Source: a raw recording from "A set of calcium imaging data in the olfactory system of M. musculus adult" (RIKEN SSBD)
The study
Two-photon GCaMP imaging in living adult mice of olfactory sensory neurons and of mitral/tufted cell dendrites in olfactory bulb glomeruli, under controlled nasal airflow and odor presentation. Trials vary airflow rate, odor, dilution, and periodic versus continuous airflow.

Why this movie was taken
It is one trial of many, from a tracheotomized mouse given guaiacol 1:1000 (inferred from the file label) for 12 s, with artificial sniffing at one cycle per 0.6 s (inferred). GCaMP3 reports calcium in mitral/tufted cells (dendrites in glomeruli, inferred). Both panels show the same 410 x 24 µm strip. Top: gray fluorescence. Bottom: dF/F against the mean of 48-53 s; black no change, red +30%, yellow +80%, white +150% or more (clipped), blue -25%, cyan -50%. Frames are 0.104 s apart, each the mean of 3 scans, from 48.0 to 75.8 s of an 81 s recording. Odor onset is not recorded; about 55 s is inferred from other sampled trials, so the end would be about 67 s. There is no motion or bleaching correction, so drift or focus change can alter dF/F.

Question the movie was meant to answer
Does the calcium signal in this strip change around the guaiacol exposure, and if so where, when, in which direction, and with any relation to the sniff cycle?

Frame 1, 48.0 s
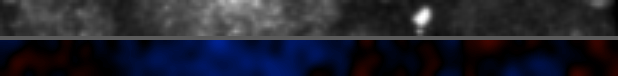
Mitral and tufted cells, the output neurons of the olfactory bulb, probably form the textured neuropil here: each sends an apical dendrite into a glomerulus, where its tuft receives glutamate from sensory axons that share one odorant receptor. Periglomerular and short-axon cells shape that input with inhibition. GCaMP3 reports dendritic calcium, which follows spiking and synaptic drive with a lag of a few hundred milliseconds, so 0.6 s sniffs may appear only as a shallow ripple on a slower signal. Because the trachea is bypassed, the pump rather than breathing sets nasal airflow. Sensory neurons can also respond to airflow pressure itself, so the pre-odor state need not be silent. Guaiacol will test which tufts are excited, suppressed or left alone.

Before the inferred onset, the tufts are near rest. The broad, bright patch, probably one glomerulus or two abutting ones, sits modestly below its own 48-53 s mean almost throughout, while the smaller patch beside it is mixed, partly slightly above. That coherent dip could be a trough in sniff-locked or spontaneous activity, or a small focus shift; one frame cannot decide. The dim stretch shows only patchy noise. The compact bright body within it, perhaps a labelled soma, shows no clear calcium change.

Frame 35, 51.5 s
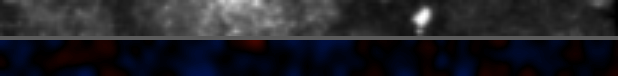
The mitral/tufted tufts of the broad patch are already driven rhythmically by the pumped airflow, before the inferred odor onset. Their calcium rises and falls once every 0.6 s through six regular cycles, cresting about 8-18% above its mean at 48.3, 48.9, 49.6, 50.2, 50.8 and 51.3 s and falling about 10-15% below it between. The dip at 48.0-48.1 s was therefore a trough in sniff-locked activity. Sensory axons probably respond to the air pressure itself; airflow without odor entrains mitral/tufted cells in rats too [PMC3027679]. GCaMP3 follows a cycle this fast here.

The smaller patch barely ripples (about 2%), which suggests separate glomeruli with different airflow sensitivity. Ripple is also nearly absent from the bright body and the tissue beside it, so shared brightening or a focus shift is an unlikely source. The dim neuropil beyond the body gives one brief rise, about 11% at 50.3 s, perhaps a spontaneous burst. A guaiacol response must exceed these swings.

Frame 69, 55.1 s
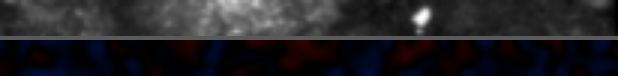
Airflow keeps pacing the broad glomerulus, while the other patches show only occasional, independent calcium events. The broad patch completes six more 0.6 s cycles, its core cresting about 7-11% above the mean and falling about 11-15% below it, with no build-up from one sniff to the next. This steadiness fits mechanical drive from a constant pump. In mice breathing normally without odor, calcium locks to the sniff in most tufted cells but few mitral cells [PMC7378796], so tufted dendrites may contribute much of it, though this movie cannot separate the two.

The smaller patch is raised by about 5% at 52.2-52.7 s, spanning a whole cycle, plausibly a brief burst of input. The dim neuropil beyond the bright body rises about 6% at 52.1 s and 8% at 54.4 s and decays within roughly half a second, again without a regular rhythm. At 55.1 s the broad patch is simply passing down from its crest at 55.0 s. No guaiacol response is evident yet.

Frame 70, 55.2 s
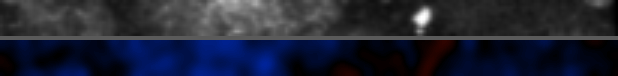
The broad glomerulus reaches the normal trough of its airflow cycle, so this dip is not a response to guaiacol. Its calcium signal falls from near its mean to about 8-10% below it in 0.1 s, having crested at 55.0 s. The same fall of roughly 10 points per frame, to the same depth or deeper, closed each earlier 0.6 s cycle, so its speed needs no special inhibition or sudden movement. Between sniffs sensory axons probably release less glutamate and calcium is pumped out of the tufts.

The smaller patch and the dim neuropil sit only about 3% below their means, within their usual flicker, as expected of glomeruli that follow airflow weakly. The bright body stays almost steady. If guaiacol arrives with the next inhalation, it should add excitation to the coming upstroke, and should do so most clearly in glomeruli that have shown little airflow response.

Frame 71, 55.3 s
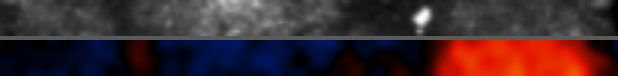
The mitral and tufted tufts in the dim neuropil beyond the bright body are now strongly excited, the first convincing guaiacol response. Within about 0.1 s, calcium signal there goes from slightly below baseline to roughly 35% above it, about three times the largest earlier event there. Such a step fits a synchronous volley: sensory axons probably release glutamate together, and external tufted cells may amplify it. The rise fills the region almost evenly and stops near the bright body, as expected of sister cells sharing one glomerulus. Such confinement, with the tissue texture in place, argues against movement.

The dim neuropil is therefore probably a glomerulus with low resting signal, not just background. The broad patch is just leaving its airflow trough: its core is still about 6% down, while its edge beside the gap is already slightly positive, as in earlier upstrokes. The strong response thus starts on the rising phase of the airflow cycle, which fits odor carried in by this inhalation.

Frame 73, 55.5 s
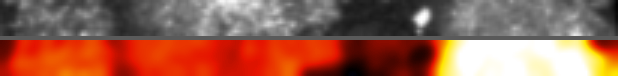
Guaiacol now excites mitral/tufted tufts in all three glomerular patches, at different times and strengths. The glomerulus beyond the bright body keeps climbing, from about 35% to about 105% at 55.4 s, then to the 150% ceiling over much of its area; its low resting signal also inflates the percentage. The broad and smaller patches turn from slightly below baseline to about 15% at 55.4 s and 33-41% by 55.5 s, about 0.1 s behind. Their sensory axons probably carry receptors less sensitive to guaiacol, so they reach threshold later as odor builds up.

The broad patch was due an airflow crest about now, but those crests reached only about 10-18%, so odor must supply most of this rise. The smaller patch hardly rippled before, so almost all of its rise is new. The rise dips at the gap between these two patches and is only about 10% in the bright body and beside it, perhaps partly out-of-focus light, so this is not uniform brightening.

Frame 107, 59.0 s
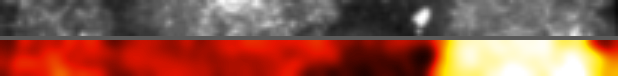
Each sniff now drives a fresh volley into all three glomeruli, and the volleys weaken as guaiacol continues. Calcium rises and falls together every 0.6 s for six cycles. The smaller patch crests near 71% at 56.1 s, then 56%, 46% and 37-39% by 58.0-58.6 s, with troughs falling from about 36% to 16%. The broad patch's core crests near 48% at 56.1 s and 36% by 58.5 s, with troughs near 10%.

The strong glomerulus adapts too, although the display ceiling hides its start: by its underlying fluorescence it crests near 190% at 56.1-56.7 s and about 156% at 58.5 s, and its troughs fall from about 148% to 104%. Sensory neurons are probably desensitizing, since habituation after prolonged odor appears to be peripheral in mouse glomeruli [PMC4585128], and periglomerular inhibition may add to it. The smaller patch adapts proportionally fastest.

Within that patch one spot stays more active than its surroundings, perhaps a dendrite adapting less than its sisters. The tissue beside the bright body rises by about 16%, then fades, probably from sparse processes or out-of-focus glomerular light.

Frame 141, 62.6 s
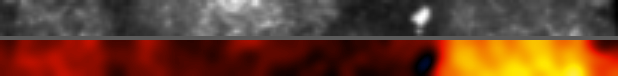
The three glomeruli now separate in how they adapt, while all keep following the 0.6 s airflow cycle. The strong glomerulus declines smoothly sniff by sniff, its calcium crests falling from about 145% at 59.1 s to 98% at 62.1 s and its troughs from 86% to 51%. The broad patch shrinks more slowly, its core's crests going from about 33% to 24% and its troughs reaching rest by 61.2 s.

The smaller patch has stopped adapting: every crest stays near 42-44% and every trough near 15-19%, so its mean holds at about 30%. Guaiacol is presumably still flowing, so sensory-neuron desensitization probably explains the falls, with inhibition of transmitter release perhaps adding to them. A falling odor supply alone should weaken all three, so the steady smaller patch suggests that adaptation differs between receptor types or their local circuits.

At 62.6 s all three are just past a trough. The strong signal never falls to rest between sniffs, since 0.6 s is too short to clear its calcium fully.

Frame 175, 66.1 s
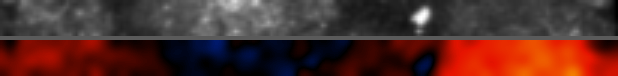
The strong and broad glomeruli keep adapting slowly, while the smaller one responds to every sniff with undiminished strength. The strong glomerulus crests near 95% at 62.7 s and 80% at 65.7 s, with troughs falling from about 48% to 38%, so its decline is levelling off. The smaller patch still swings between about 17% and 41-45%. The broad patch's core falls from crests of about 20% to 10%, and its troughs sink to about 10% below rest by 66.0 s.

The broad patch is thus approaching its pre-odor range, an airflow rhythm around a mean close to rest. Its troughs are no deeper than before odor, so suppression is not shown. Desensitization may have removed most of its odor response and left mechanical drive.

The smaller patch's calcium lags the broad patch's by roughly 0.05 s within each cycle. Such a glomerulus-specific delay, with the rhythm nearly absent beside the bright body, favors neural input over shared movement. Slight tissue displacement, under about 1 µm, does appear along the body's edges.

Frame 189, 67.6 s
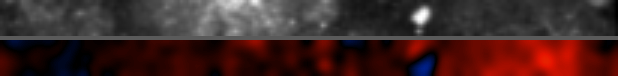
The odor-driven volleys stop, while the airflow rhythm in the broad glomerulus continues. The strong glomerulus gives its last two guaiacol volleys, cresting near 78% at 66.3 s and 72% at 66.9 s with a trough near 39% between, and the smaller patch follows at about 40%, 16% and 41%. The next volley, due at about 67.5 s, fails in both: by 67.6 s the strong glomerulus has fallen to about 20% and the smaller patch to rest. The strong signal halves in roughly 0.3 s, consistent with odor withdrawal and calcium clearance seen through GCaMP3.

The broad patch crests on schedule at 66.3, 66.8 and 67.5 s, the last at about 13% in its core while the others collapse. The pump was therefore still running, and this patch answers airflow without needing guaiacol, just as before onset. The last crest exceeds the 5-10% of the two before it, perhaps because inhibition from its neighbours was released, though one crest cannot show that.

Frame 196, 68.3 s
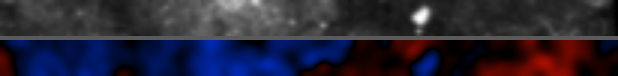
The strong glomerulus finishes losing its odor-evoked calcium, falling from about 20% to 8% without a new sniff-sized rise, which fits guaiacol having gone while residual calcium clears; one spot in it stays highest. The smaller patch drops below rest at 67.7 s and stays about 6-8% under it, without its odor-period rhythm, perhaps through post-odor inhibition, although drift could do the same.

The broad patch keeps following the airflow: its core is down about 10% at 67.8 s, slightly positive at 68.0-68.1 s and down about 11% at 68.3 s, while its edge beside the gap swings higher, to about 16% at 68.0 s. This continues the 0.6 s rhythm present before and during odor, so sensory axons responding to air pressure are probably still driving it. Its fast falls match those of the pre-odor cycles, and the bright body stays steady. The core's crest is now weaker than the edge's, the first hint that the two parts of this patch, perhaps two abutting glomeruli, respond differently.

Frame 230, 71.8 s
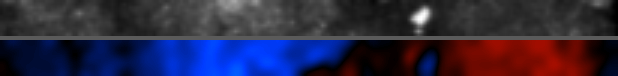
The core of the broad glomerulus sinks below rest after guaiacol has gone, and its airflow response shrinks as it does. Both phases of the cycle fall: crests go from about 4% below rest at 68.6 s to 20% below at 71.7 s, and troughs from about 17% to 27% below, so this is a real downward trend in signal rather than sampled sniff phase. Its swing narrows to less than half the pre-odor size, while the edge beside the gap keeps nearly its full swing. Inhibition from periglomerular or short-axon cells, or reduced sensory-axon release, could do both.

The strong glomerulus bottoms near 6-7% at 68.5-69.1 s, then begins to follow the airflow, cresting at about 12-20% with troughs near 3-7%. It barely rippled before odor, so residual guaiacol sampled by each sniff, or heightened airflow sensitivity, could sustain this. The smaller patch stays about 5-10% down. The opposite trends exclude uniform bleaching, and the bright body holds steady, but slow focus drift could still affect the baseline.

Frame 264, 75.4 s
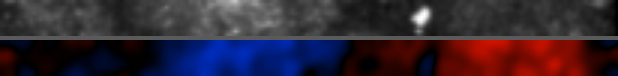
The broad glomerulus stays suppressed relative to its pre-odor state but begins a small recovery. Its core's crests rise from about 20% below rest at 71.7 s to 13% below at 75.3 s, whereas its troughs barely move, from about 28% to 26% below. Most of the gain is therefore a stronger calcium rise with each sniff rather than a lifted floor, as if inhibition were fading or sensory axons were releasing more transmitter again. The edge beside the gap crests slightly above rest. The smaller patch drifts from about 6% below rest to about 3% below, averaged over the cycle.

The strong glomerulus keeps its post-odor airflow rhythm, cresting near 13-19% and falling to 0-4% every 0.6 s, around a steady mean of about 10%. GCaMP3 decay alone should not last some 8 s after the inferred odor end, so renewed input with each sniff, from residual odor or airflow, probably sustains it. Slow focus drift could contribute to the shared upward trend, but not easily to sniff-by-sniff swings confined to glomeruli.

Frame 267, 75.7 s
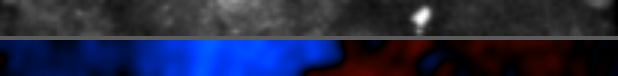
All three glomeruli lose mitral/tufted calcium together over about 0.3 s, the falling phase of one more airflow cycle. The strong glomerulus drops from about 18% above rest to 3%, the smaller patch from rest to about 7% below, and the broad patch's core from about 14% to 25% below, levelling off after 75.6 s. The broad patch's edge beside the gap falls too, from rest to about 12% below. Between inhalations the sensory axons are probably quieter, and the tufts clear the calcium admitted by the last volley.

The same fall has followed each crest since the strong glomerulus regained its rhythm, so airflow or residual odor is still reaching these axons several seconds after guaiacol ended. The tissue between the broad patch and the bright body stays about 5% above rest without falling, and the body hardly changes, arguing against uniform dimming. Pump-linked axial movement is not fully excluded, but it would have to act on the glomeruli alone.

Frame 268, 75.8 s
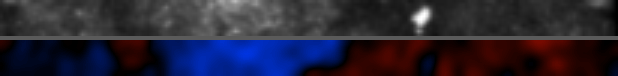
The mitral/tufted tufts begin the next airflow cycle, as a new volley from sensory axons would predict. Within 0.1 s the broad patch recovers furthest at its edge beside the gap, from about 12% below rest to 2% above, and in its core from about 25% to 17% below. The gap goes from about 6% below rest to 2% above, the smaller patch eases from 7% to 3% below, and the strong glomerulus has only started upward, from about 3% to 6%.

This order suits earlier post-odor cycles, in which the strong glomerulus lagged the broad patch by nearly 0.1 s, so the rise is more than one frame's flicker. The core's lower level persists beneath the rhythm, perhaps because inhibition there continues or its axons receive weaker drive. The bright body barely changes, so sideways movement is unlikely. Guaiacol's excitation and the 0.6 s rhythm are both clear; the airflow itself was not recorded, and lasting suppression remains suggestive because slow focus drift is not excluded.

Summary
Sensory axons sharing one odorant receptor excite mitral/tufted tufts in a glomerulus, while local interneurons restrain them; GCaMP3 reports the resulting dendritic calcium with a lag. Before the inferred onset (48.0-55.2 s), the broad patch already followed the airflow, swinging about 10% either side of its mean every 0.6 s, while the smaller and dim patches barely did. The dim glomerulus beyond the bright body rose to about 35% at 55.3 s, passed the 150% ceiling by 55.6 s and crested near 190% (estimated from the underlying fluorescence) at 56.1 s. The other two followed about 0.1 s later, cresting near 48% (broad) and 71% (smaller). Every sniff then drove a volley in all three. The smaller patch adapted within about 2.5 s and then held steady at about 30%; the strong and broad ones declined sniff by sniff. Guaiacol volleys ended after 66.9 s. Afterwards the strong glomerulus rippled around about 10% above rest, and the broad patch's core sank to about 23% below it by 72 s, recovering slightly to about 20% by 75 s.

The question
Largely answered. Calcium clearly rises from 55.3 s, most strongly and earliest in the glomerulus beyond the bright body, and more weakly in the other two from 55.4 s. The odor-evoked volleys stop near 67.5 s. Attribution to guaiacol rests on inferred timing. The sniff relation is clear: a 0.6 s rhythm runs in the broad patch before, during and after odor, in the smaller patch mainly during odor, and in the strong glomerulus during and after odor. It is nearly absent from the tissue before the bright body and from the body before odor, which argues against pump-linked movement, though axial motion is not fully excluded. Airflow was not recorded, so the phase relative to inhalation is unknown. A decrease follows in the broad patch at both crest and trough of the cycle; slow focus drift could contribute, so suppression is probable rather than proven.

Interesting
First, one glomerulus followed airflow before odor while its neighbours hardly did. Mechanosensitive sensory axons could explain this: airflow without odor entrains mitral/tufted cells in rats [PMC3027679]. The rhythm is clear; its cause is a likely guess. Pausing or slowing the pump without odor would test it.

Second, after odor the broad patch's core lost both baseline and most of its airflow swing, its edge kept its swing, and the strong glomerulus gained one. Lasting inhibition or reduced transmitter release in the core, beside residual odor drive in the strong glomerulus, could do this. Confidence is moderate. Odor-free trials, a structural reference channel and local GABA-receptor block would help, with GABA-B block testing release.

Third, adaptation differed: the smaller patch fell quickly and then held, whereas the strong and broad ones declined throughout. Desensitization that differs between receptors is likely, since habituation after prolonged odor appears peripheral in mouse glomeruli [PMC4585128], but local inhibition could contribute. I am fairly sure of the difference. Imaging calcium in the sensory axons of the same glomeruli across concentrations would separate these.

